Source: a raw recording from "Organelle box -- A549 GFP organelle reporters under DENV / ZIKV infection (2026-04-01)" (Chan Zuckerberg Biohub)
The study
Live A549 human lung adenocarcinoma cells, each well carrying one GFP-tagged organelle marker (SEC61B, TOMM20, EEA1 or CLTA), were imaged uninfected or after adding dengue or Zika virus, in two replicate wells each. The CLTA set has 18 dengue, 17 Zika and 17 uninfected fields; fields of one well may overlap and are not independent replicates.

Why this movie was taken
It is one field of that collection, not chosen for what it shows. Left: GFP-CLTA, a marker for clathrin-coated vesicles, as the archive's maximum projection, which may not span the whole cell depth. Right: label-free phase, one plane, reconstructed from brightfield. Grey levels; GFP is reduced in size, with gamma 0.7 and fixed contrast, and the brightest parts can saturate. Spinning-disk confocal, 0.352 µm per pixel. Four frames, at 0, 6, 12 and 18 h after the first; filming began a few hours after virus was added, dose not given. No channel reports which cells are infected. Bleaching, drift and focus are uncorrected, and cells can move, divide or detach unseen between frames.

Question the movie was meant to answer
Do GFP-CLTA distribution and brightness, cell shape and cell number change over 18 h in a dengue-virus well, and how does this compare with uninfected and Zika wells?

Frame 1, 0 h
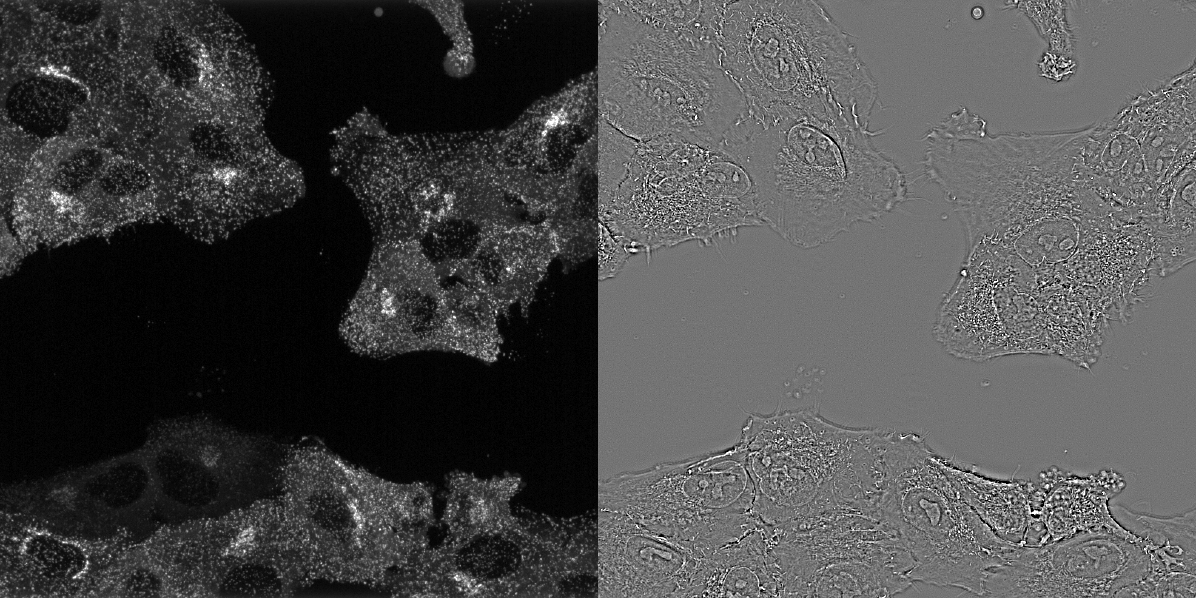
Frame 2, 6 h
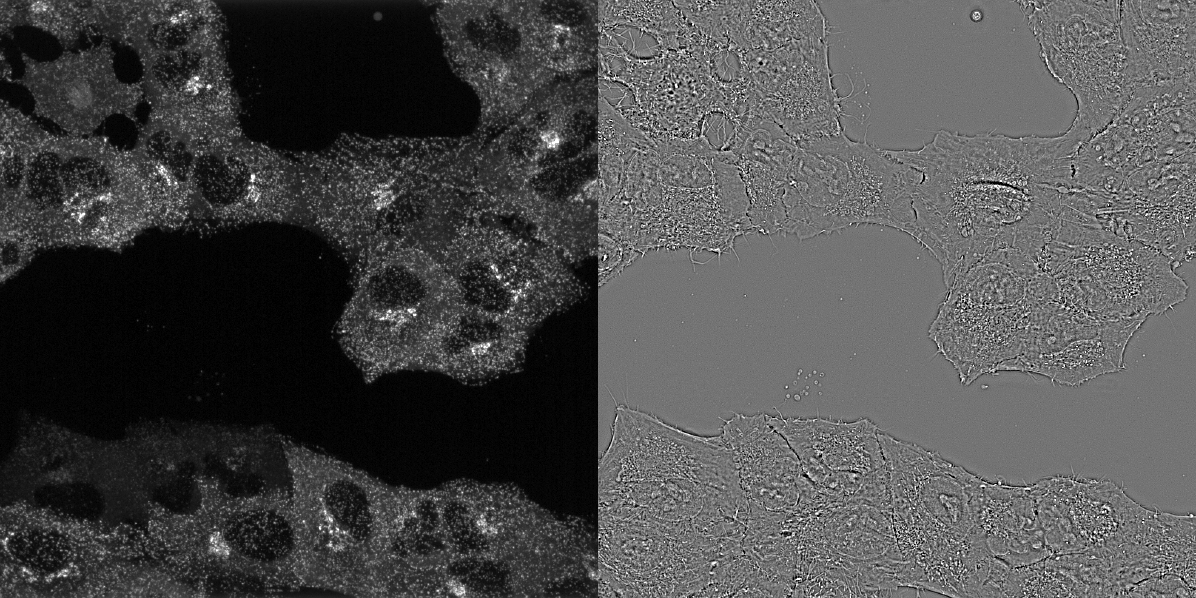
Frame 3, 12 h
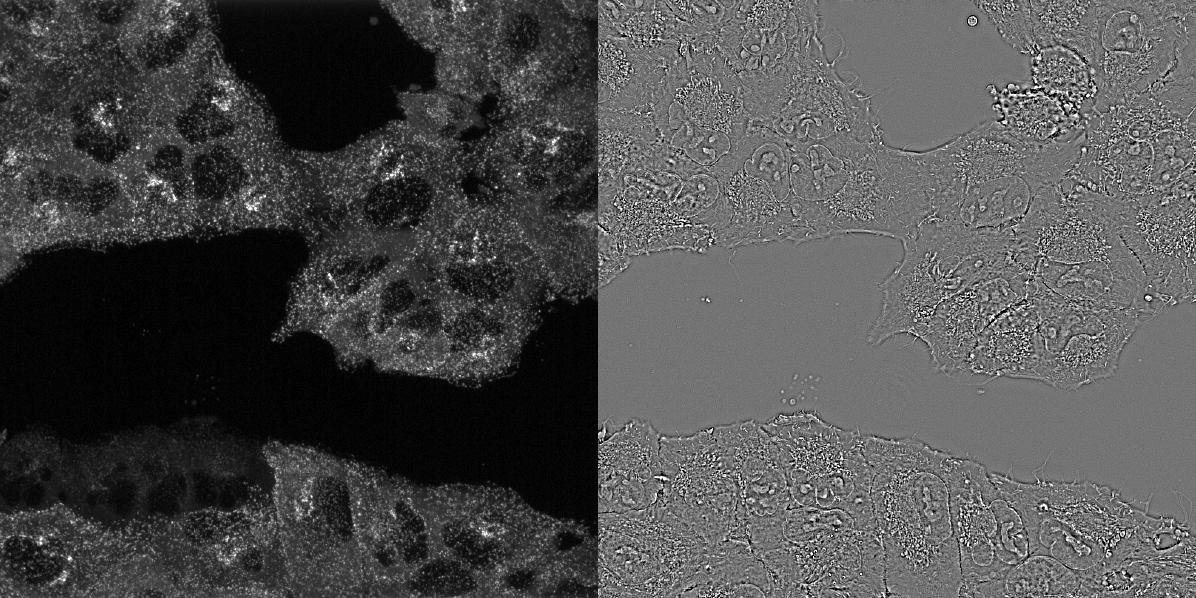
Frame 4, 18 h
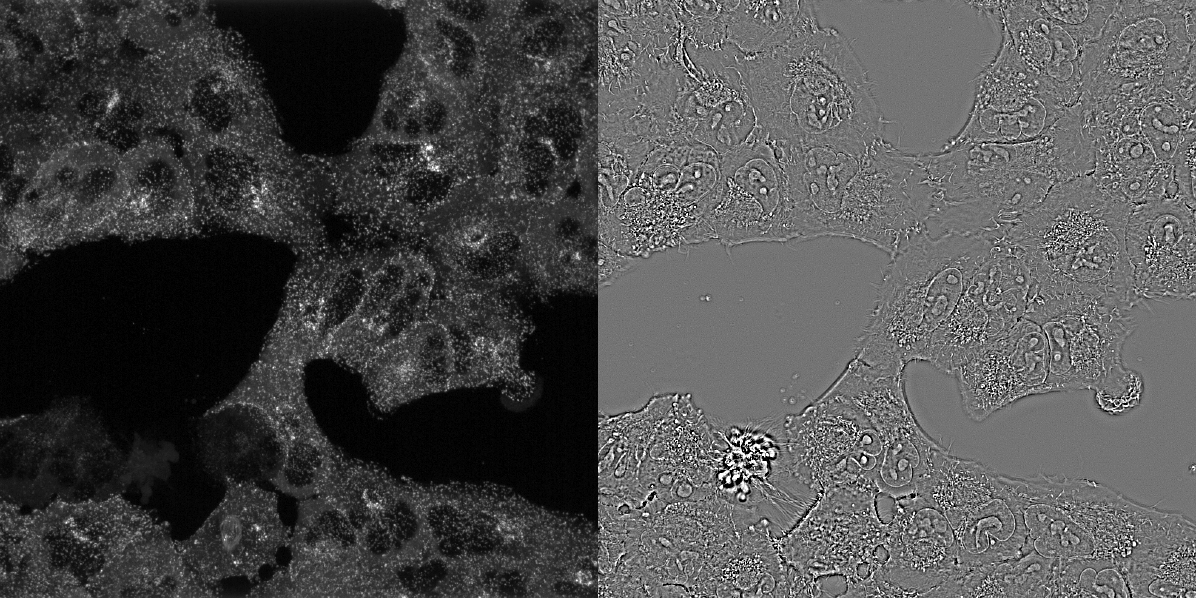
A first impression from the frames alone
Both blebbing sites are later occupied by a cell with several small, clustered nuclear shadows. At 6 h, close to where the lower-island pair blebbed at 0 h, GFP-CLTA is excluded from a tight group of small dark shadows instead of one oval nucleus. At 18 h the place of the 12 h blebbing pair holds about three small round shadows grouped under one clathrin cluster. The notes read both sites as ordinary respreading. Two similar sequences would also fit abnormal mitotic exit: failed cytokinesis, multilobed nuclei or micronucleation. Two daughters with adjacent lobed nuclei, or vacuoles that exclude GFP, could look the same. Cell identity across 6 h is inferred, and uninfected fields also show notched nuclei, so no virus effect follows.

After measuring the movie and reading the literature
Blebbing cell pairs precede neighbours with lobed nuclei
Where two pairs of blebbing cells had been, two neighbouring cells with lobed nuclei are seen six hours later, and similar nuclei occur in uninfected wells, so neither failed division nor a virus effect is shown.

What cannot be tested comes first. No DNA, envelope, membrane or infection marker is shown, only one phase plane, and frames are 6 h apart. Sisterhood, cell identity and nuclear continuity in depth are therefore inferred, and a virus effect is untested. The one other clear blebbing pair that could be followed, in another field of the same dengue well, gave notched or round nuclei rather than clustered shadows.

The shadows themselves are real at 2 of 2 sites. At 18 h three round areas have about a quarter of cytoplasmic GFP; at 6 h the lower site has four or five patches. Both sites earlier held two apposed, rounded, blebbing cells, consistent with daughters late in division, though no frame shows that division.

The description 'a cell with several shadows' needs changing. At 2 of 2 sites there are two neighbours one frame later, by phase borders and clathrin clusters. This argues against failed cytokinesis. Whether each cell has one nucleus is less secure: 1 of 4 cells shows a clearly joined outline at that frame, the three-lobed upper nucleus with a nucleolus-like band from lobe to lobe. GFP along that bridge is intermediate, closer to cytoplasm than to the lobes. The lower outlines are unreadable at 6 h, and two later round outlines look nearly closed. By 18 h the lower pair appears as a horseshoe and a lobed nucleus.

A maximum projection could produce part of this: cytoplasm over or between lobes splits one nucleus into several shadows. It could equally hide a connection or a gap. Phase is not projected, and shows lobed outlines independently, but only in one plane.

Lobed or multi-part nuclei were seen in all five other movies, including two uninfected ones. In uninfected D2, one round nucleus at 6 h is apparently followed by two cells with lobed nuclei at 12 h. So virus is not required. Rates are not compared: my automated count changed order with threshold, and of 36 shuffled flags only 7 were clearly lobed and 11 were not nuclei. I withdraw it as evidence.

The nearest paper opened, PMC7072206, describes doughnut-shaped post-mitotic nuclei around centrosome and Golgi after TPX2 overexpression; PMC4350100 notes lobulated nuclei in cancer cells. What is left as new is only an unperturbed, label-free example.

I favour two respread daughters with lobed nuclei, at about 70%. Separate nuclear fragments in at least one cell remain possible. The archived z-stack would be the first test.

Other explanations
Partly separate nuclear bodies or micronuclei in at least one of the four cells: about 20%, overlapping the above. For: nearly closed round outlines at (385, 555) at 12 h and (447, 28) at 18 h. Against: each abuts the main outline in one plane, and the lower left nucleus is a horseshoe at 18 h.
Failed cytokinesis with two or more nuclei in one cell: about 5% at either site. Against: two cells at both sites.
Vacuoles: about 3%. Against: envelope-like outlines, some with nucleoli.
Other cells moved in: about 10%, not excluded.
Virus effect: not tested. No infection channel, 2 sites, and the counts available cannot measure it. Lobed nuclei in uninfected wells show only that virus is not required.

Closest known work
Nearest opened: PMC7072206 (passages). Excess TPX2 in RPE-1 gives doughnut-shaped post-mitotic nuclei, often with centrosome and Golgi in the hole. Same: misshapen daughter nuclei beside a juxtanuclear organelle region. Differs: induced, with DNA and lamin markers.
PMC4350100 (passages): YB-1 knockdown in HeLa gives lobulated G1 nuclei; it also states that lobulated nuclei occur in cancer cells. Differs: perturbation and stains.
PMC5303270 (passages): dengue and Zika cause extra centriolar foci and spindle defects in HeLa. Same virus family; different cells and readout.
PMC10308086 (passages): excess lamina area allows folded nuclear shapes; general mechanism only.
PMC3206950 and PMC11647624: abstracts only, bleb-coupled nuclear budding and vimentin at nuclear concavities; leads, not tests.
Left as new: only an unperturbed A549 example in label-free phase, with inferred lineage; no new mechanism.

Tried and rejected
Automated multi-shadow count, withdrawn as evidence. It flags both named sites and gave main 11%, DENV D4 field 5 13%, DENV D3 13%, ZIKV 13%, uninfected D2 19%, uninfected D1 16%, but the order changes with threshold: at 0.70, 12.6, 10.6, 14.7, 14.4, 10.7, 12.3%; at 0.55, 12.0, 19.4, 19.6, 12.1, 20.3, 17.1%.
Label-hidden scoring of 36 shuffled flagged groups: 7 lobed, 1 lobed or double, 7 ordinary oval, 6 two or more neighbouring nuclei, 11 no nucleus, 4 unclear. Lobed: dengue 3 of 18, Zika 2 of 6, uninfected 2 of 12. One crop, the 6 h site, was recognised, so scoring was not fully blind; one scorer; too few to compare conditions. At most 8 of 36 flags were what the count was meant to find.
Phase-texture threshold for blebbing pairs: merged whole sheets, unusable. Shadow solidity: low in most large shadows everywhere. Blebbing pair in uninfected D1: last frame only. DENV D4 field 5 blebbing cell at (410, 240): not a clear pair.

